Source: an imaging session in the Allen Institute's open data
# Fast motion quiets a column of visual cortex but excites cells in one thin band

A moving, high-contrast pattern is the standard way to excite visual cortex. In this mouse, as long as it sat still, such patterns lowered the average activity of the upper cortical layers, and the faster they moved the lower it went. The fastest suppressed three quarters of the neurons.

The exceptions had an address. Most neurons that were excited by fast motion lay in a band about 240 µm below the surface. There they made up a quarter of the population, and 80 µm deeper they made up one cell in fifty. Strong patterns also set the resting circuit pulsing at nearly five cycles per second. When the mouse ran, the pulsing vanished, and slow patterns that had lowered activity now raised it.

## The circuit and the experiment

Primary visual cortex (V1) receives the eye's signals through the thalamus, chiefly in layer 4. Layer 4 drives layer 2/3, whose pyramidal cells project to higher visual areas. Above them lies layer 1, where the few neurons are inhibitory and many inputs come from distant parts of the brain.

This five-month-old male mouse carried the calcium indicator jGCaMP8s in excitatory and inhibitory neurons alike, tethered to ribosomes to keep it in the cell body. A two-photon microscope followed 2,329 neurons for 63 minutes in a column 400 µm wide. Its eight planes ran from 42 to 321 µm deep, which probably spans layer 1 to the top of layer 4. Activity is given as ΔF/F, the percentage by which a cell's fluorescence exceeds its own baseline. It tracks firing but does not count spikes.

The mouse had no task. It stood on a freely turning disc and watched striped gratings drift in eight directions, each for two seconds with one second of grey in between. In two blocks the contrast varied from 5 to 80% at a drift rate of 1 Hz. In two others the drift rate varied from 1 to 15 Hz (25 to 375 degrees per second) at 80% contrast. Occasional blank trials gave a grey-screen reference, and six minutes of grey divided the session. The mouse was still on 945 of 1,120 trials and ran on 137. Numbers refer to the still mouse unless running is mentioned.

## 1. The faster the grating, the quieter the column

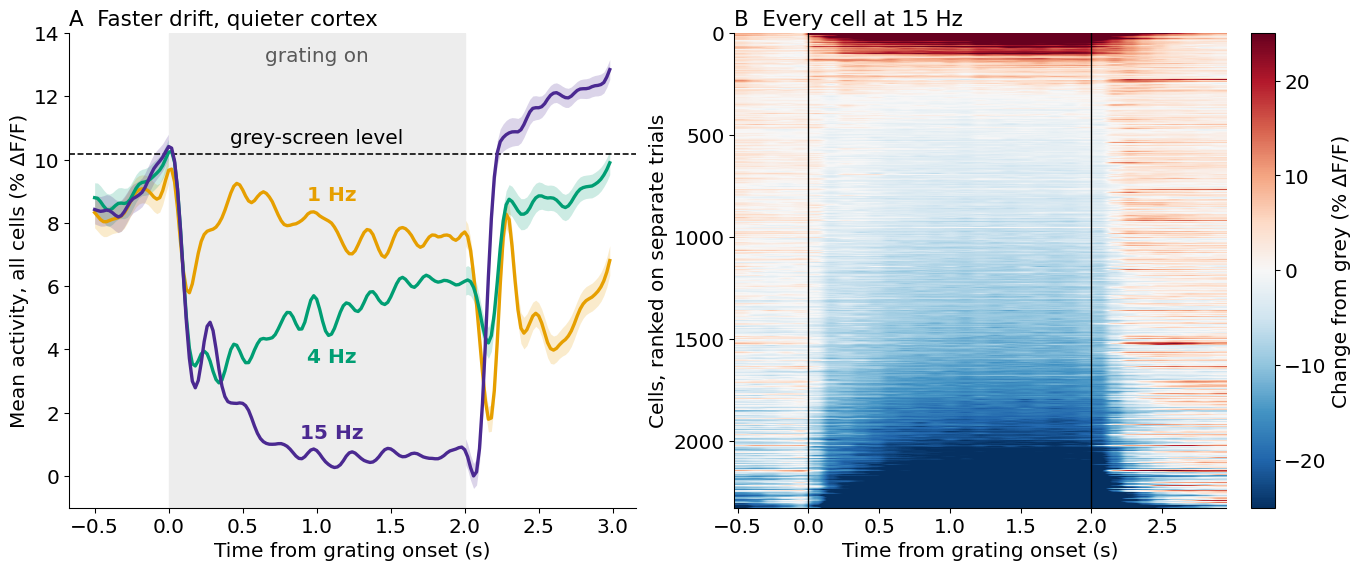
Neurons were far from idle in front of a grey screen. They averaged 10.2% ΔF/F on blank trials and 8.8% during the long grey period. Gratings at 1, 2, 4, 8 and 15 Hz brought that average down to 7.8, 6.4, 5.2, 2.3 and 1.2% (panel A shows three of these). At 1 Hz, taking all directions together, 27% of cells were significantly suppressed and 19% excited. At 15 Hz, 75% were suppressed and 9% excited (panel B). Counting cells excited by any single direction raises the excited share to 52% at 1 Hz, but only to 16% at 15 Hz. The fall at 15 Hz was half complete about 0.12 s after the grating appeared. The column stayed below its average blank level on every one of 104 such trials.

The dimming belongs to the cells. Small specks in the top plane, presumably inert, dimmed by about 1% of their brightness, while cell bodies beside them dimmed by 14%. The suppression appeared in both early and late blocks, in 77% and 70% of cells. Its exact reach is less certain: under the harshest correction for stray light from surrounding tissue, 52% of cells remained suppressed. The mouse was evidently still seeing, because the population's activity identified the direction of a 15 Hz grating on 99% of held-out trials, where chance is one in eight.

In anaesthetised mice, V1 is known to favour slower drift than its thalamic input does (Camillo and colleagues, 2020). A cortex that merely failed to follow fast motion would stay at its grey-screen level, however, and this one fell far below it. One possible explanation is that fast gratings go on driving inhibitory neurons after most excitatory cells have stopped responding. Another is that they reduce a steady thalamic input that sustains activity on grey. The deepest plane, nearest the thalamic input, was the most thoroughly suppressed, at 92% of cells, but it also had more activity to lose. Among cells that were active on grey, about nine in ten were suppressed at 121 to 199 µm as well. The fall came at nearly the same moment at every depth, so its origin remains open.

## 2. A thin band of neurons prefers the fastest motion

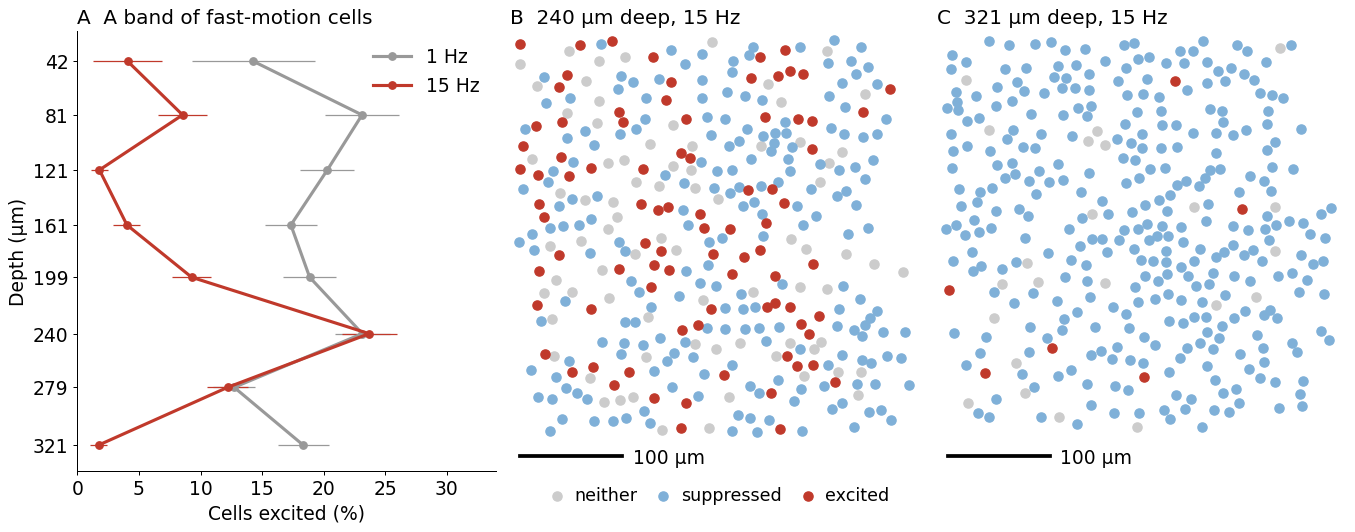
The 207 neurons excited at 15 Hz were sharply layered (panel A). They made up 2% of cells at 121 µm, 4% at 161 µm, 9% at 199 µm, 24% at 240 µm, 12% at 279 µm and 2% at 321 µm. The three planes from 199 to 279 µm held 46% of all neurons but 79% of these. A smaller group, 17 cells, lay at 81 µm. Even at 240 µm, 54% of cells were suppressed, and the excited cells were scattered among them with little or no clustering (panels B and C).

The band emerged as the drift grew faster. Slow gratings excited 13 to 23% of cells at every depth. At 240 µm the share then stayed near a quarter at every rate, while in most other planes it collapsed. That plane had some edge even at 1 Hz, where 69% of its cells answered at least one direction, against about half elsewhere. The 15 Hz peak appeared separately in the two drift-rate blocks, at 21% and 24%, and survived the harsh correction for stray light. Of the cells picked out in the early block, 97% were again above their grey level in the late one.

These neurons behaved almost as the inverse of the majority. They were nearly quiet on grey, at 2% ΔF/F, and rose to 7% at 1 Hz and 23% at 15 Hz. More than half responded best to the fastest rate shown, so their true optimum may be faster still. They were also selective: 93% distinguished among directions. On held-out trials they rose 59% ΔF/F above grey for their preferred direction, 32% for the opposite one and only 8% for gratings at right angles.

The band therefore held the clearest account of fast motion. A sample of 190 cells from 240 µm identified the direction of a 15 Hz grating on essentially every trial, and one from 279 µm did nearly as well. Equal samples from 321 µm, or from 81 to 161 µm, managed 64 to 73%. At 1 Hz each of these depths reached at least 97%. The band had no monopoly, though, since all the suppressed cells together still gave the direction of fast motion on 88% of trials.

It is tempting to cast the fast-motion cells as the inhibitory neurons that silence the rest, but their sharp tuning is more typical of pyramidal cells. Single trials do not settle the matter: whether stronger responses in the band went with deeper suppression of the others depended on the correction for stray light. One guess is that they are an excitatory population in lower layer 2/3 with its own supply of fast input. The plane beneath them had little excitation to pass on, although most of layer 4 probably lay out of view. Depth within layer 2/3 is known to relate to projection target: cells projecting to medial visual areas sit higher, on average, than those projecting to lateral ones (Major and colleagues, 2025). Where the band's axons go is unknown.

## 3. Fast and slow gratings leave opposite aftermaths

When a 15 Hz grating ended, the column recovered halfway in about 0.15 s and went on to average 11.6% ΔF/F for the rest of the grey interval. One in five suppressed neurons, 348 cells, overshot significantly, reaching 22% against their usual 9% on grey. Only 13% of these cared which way the grating had moved. The rebound mostly reports that fast motion has stopped, as would be expected of cells released from a broad inhibition.

The end of a slow grating pushed activity further down. After a 1 Hz grating at 80% contrast, the population dropped to a sharp trough at 0.17 s, bounced back briefly and sank again. It averaged 4.4% ΔF/F, compared with 7.4% during the grating. This after-suppression grew with contrast. The further drop came from the cells that the grating had excited, but their fatigue cannot be the whole story. Neurons that no direction had excited sat near 4.5% both during and after the grating, against 12% in the long grey period. Their suppression outlasted the stimulus.

The same grey screen thus met a lively or a quiet cortex depending on what had just left it. One guess is that slow stripes leave a brief afterimage, so that their removal acts as a new stimulus. Fast stripes would average out at each point on the retina and leave none.

## 4. Strong gratings set the resting column pulsing

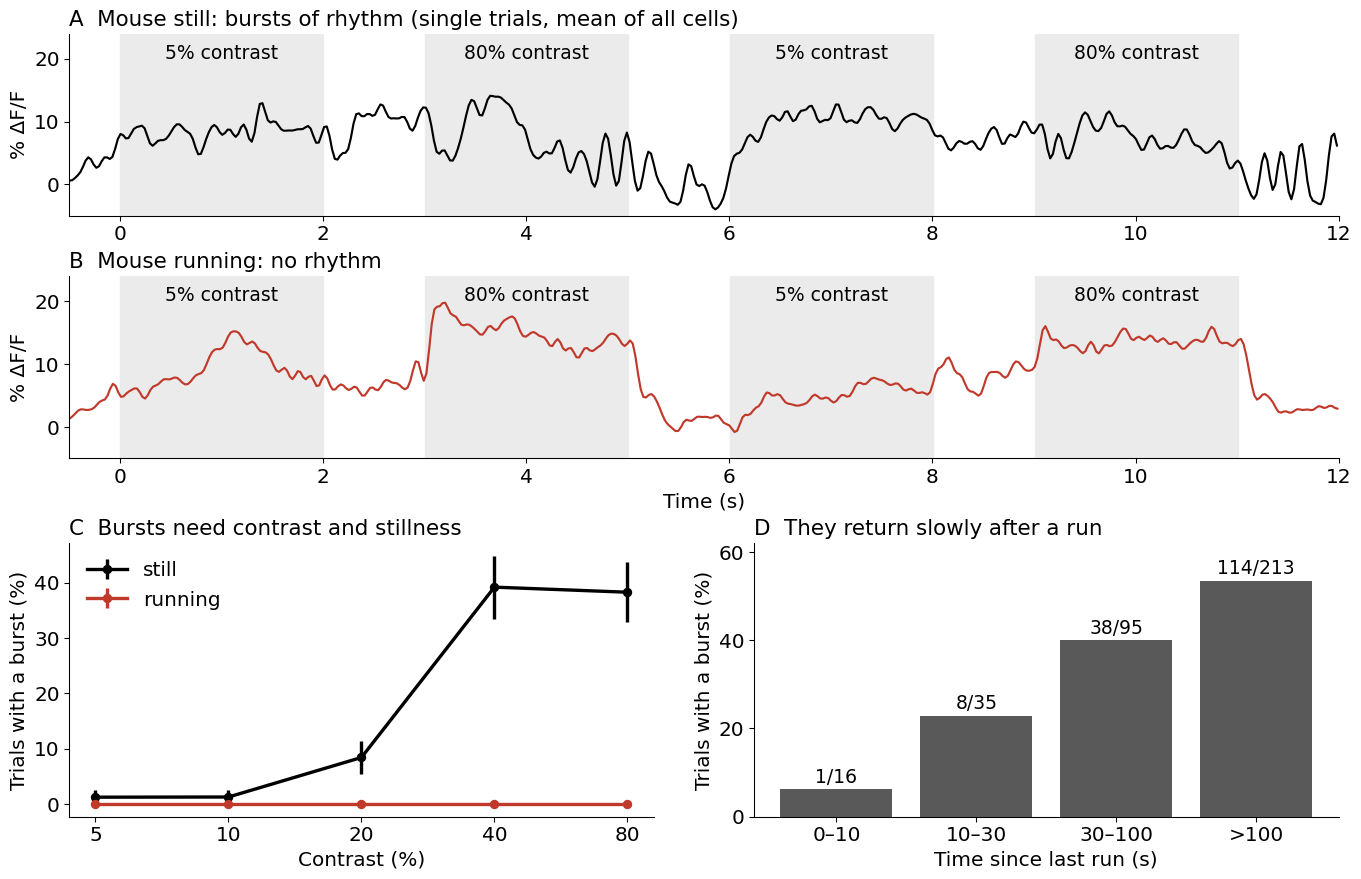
On single trials the population often broke into a rhythm (panel A). The session held 286 such bursts, each with at least three large successive peaks. Their median frequency was 4.7 Hz, and the middle half of cycles fell between 4.0 and 5.1 Hz. A typical burst had four peaks, lasted 0.7 s and spanned 14% ΔF/F from its lowest point to its highest. A single cycle swung by about 9%, as much as the whole difference between grey and the fastest grating.

All eight planes took part. Even after the harsh correction for stray light, 91% of cells rose and fell with the rhythm, including most fast-motion cells, and almost none moved against it. Movement of the brain should brighten some cells and dim others, and the disc was at rest during bursts. Nor did the rhythm copy the stimulus. It stayed between 4.3 and 5.6 Hz while the drift rate varied fifteenfold. With slow gratings it usually began late in the presentation or just after the end.

Bursts needed a strong stimulus and a still animal (panel C). They occurred on 60 of 155 still trials with 1 Hz gratings at 40 or 80% contrast, but on only 2 of 156 at 5 or 10%. None occurred on blank trials or in the long grey period. None occurred on any of the 137 running trials, 52 of which showed those same strong, slow gratings (panel B).

The circuit regained its readiness to oscillate slowly (panel D). Strong gratings at 1 or 2 Hz evoked a burst on only 1 of 16 trials within ten seconds of a run. That rose to 23% at 10 to 30 s, 40% at 30 to 100 s and 54% thereafter. A motionless mouse is therefore not in one cortical state, and the state that accompanies running takes tens of seconds at least to fade.

The bursts resemble the visually evoked 3–5 Hz oscillations that reduce the responsiveness of V1 neurons (Einstein and colleagues, 2017), which have been tied to the loop between cortex and thalamus (Nestvogel and McCormick, 2022). Here the cost was modest: excited cells responded about 10% less on trials with a burst. Familiar stimuli are also known to promote such rhythms (Gao and colleagues, 2021), and bursts to the same grating did rise from 34% of trials in the first block to 54% in the last. But the mouse also ran less as the hour went on, and time since the last run could account for that trend. Falling arousal may be what lets the thalamic loop ring, although a part for familiarity cannot be excluded.

## 5. Running reverses the effect of contrast

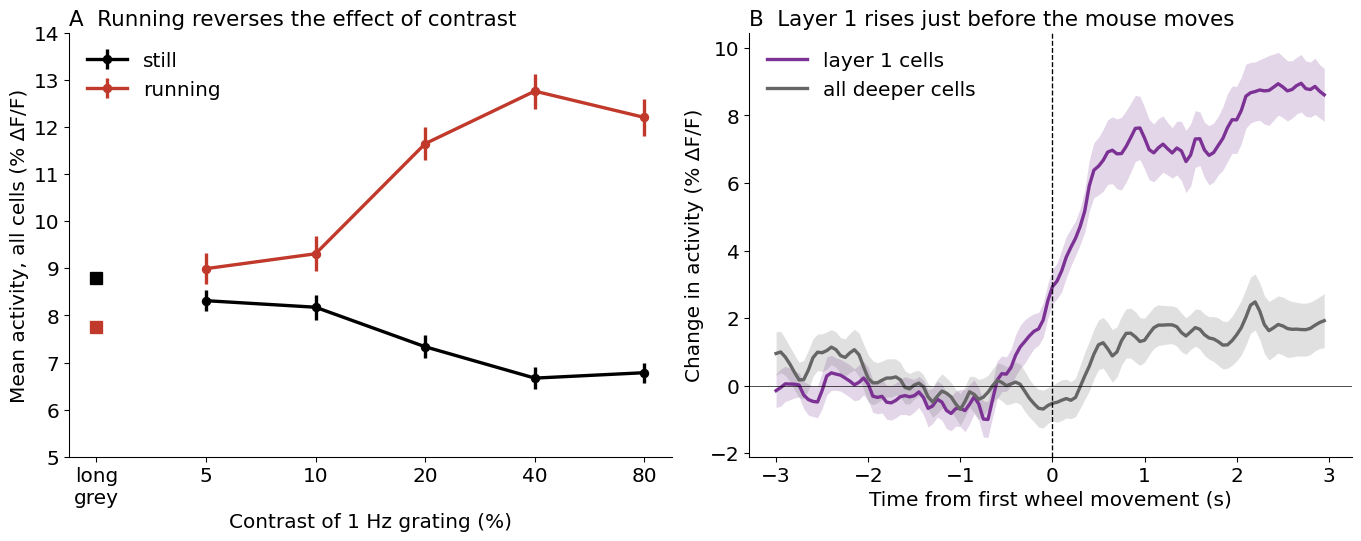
In the still mouse, raising the contrast of a slow grating from 5 to 80% lowered mean activity from 8.3 to 6.8% ΔF/F. This fall came mainly from the deeper half of the column and was absent at 81 and 121 µm. In the running mouse the same change raised activity from 9.0 to 12.2% (panel A). The reversal appeared in both contrast blocks. In all 12 runs that allowed the comparison, strong gratings evoked more activity than on nearby still trials. Leaving out trials with rhythmic bursts barely narrowed the gap.

Running did not simply add activity. During the long grey period the population averaged 7.8% ΔF/F when running and 8.8% when still. With slow gratings on the screen, running increased activity in 42% of cells and decreased it in 11%. What changed was the balance between the excitation and the suppression that a stimulus brings.

Running is well known to strengthen visual responses, and its effects on V1 cell types depend on whether there is anything to see (Pakan and colleagues, 2016). One candidate mechanism is the mutual inhibition between two classes of interneuron, VIP and somatostatin cells, which is thought to set cortical gain (Millman and colleagues, 2020). It is unlikely to be a simple release from inhibition, since Pakan and colleagues found that running activates both classes during visual stimulation. In this column the change was large enough to decide whether a grating raised or lowered average activity.

Whether running also rescues the cortex from fast motion remains open. Only four running trials had 8 or 15 Hz gratings. They gave 5 to 6% ΔF/F, above the still value but below grey.

## 6. A few layer 1 cells stir just before the mouse moves

The 49 neurons of the top plane were unusually tied to behaviour. On the grey screen, 35% of them followed running (correlation above 0.3), compared with 6% of deeper cells.

The plane's activity began to climb within the half second before the disc first moved (panel B of the last figure). In the final quarter second it was 2.1% ΔF/F above its earlier level, and it was raised before 18 of 24 starts. It reached about 8% once the run was under way. Five cells supplied most of the early rise. The average of all deeper cells showed no lead, although the most running-sensitive among them rose just as early and at least as much. Layer 1 gave no clear warning more than half a second ahead.

These cells probably receive an arousal or movement signal from outside V1, perhaps carried by acetylcholine. The lead is short, however, and a shift of posture could precede the first turn of the disc. The specks in that plane gave a noisy upward blip at the same moment. Allowing for them left the rise intact, but a small contribution from tissue movement cannot be excluded.

## 7. Few cells ignore the screen, and similar cells fluctuate together

A search for excitation alone would have classed much of this column as unresponsive. About 60% of neurons were significantly excited by at least one of the 80 grating conditions (half to 70%, depending on the strictness of the test). For 11%, even their best grating left them below the grey level on held-out trials. Yet activity depended on the stimulus in about 99% of cells, a figure that leftover stray light may inflate somewhat. Only a handful of cells showed no visual influence by any test, and most of them were in layer 1. Most apparently unresponsive neurons were registering the stimulus by becoming quieter.

Trial-to-trial fluctuations were weakly shared, with an average correlation of 0.06 between pairs, or half that under the harsh correction for stray light. Distance mattered little: close neighbours gave 0.08 and cells more than 200 µm apart gave 0.06. Preference mattered more. Pairs with very similar tuning correlated at 0.14 and pairs with opposed tuning at 0.02, and a weaker version of this difference persisted on grey.

The fast-motion cells of the band followed this rule. They correlated at 0.07 with each other and at 0.03 with the suppressed cells among which they sat. Shared inputs or selective connections may bind them into a partly separate network within the same tissue.

## What this session leaves open

These results come from one column in one mouse. Cell types were not identified, layers were inferred from depth, and neither pupil nor eye position was available. Only one stripe width was used, so a preference for speed cannot be told from one for rapid flicker. The indicator also reports modest ongoing activity well, which may make suppression more visible here than in other recordings.

The band is the finding most worth testing elsewhere. If its neurons prove to share a molecular identity or a projection target, then lower layer 2/3 contains a distinct channel for fast motion, one that is most active when the cortex around it is quietest.

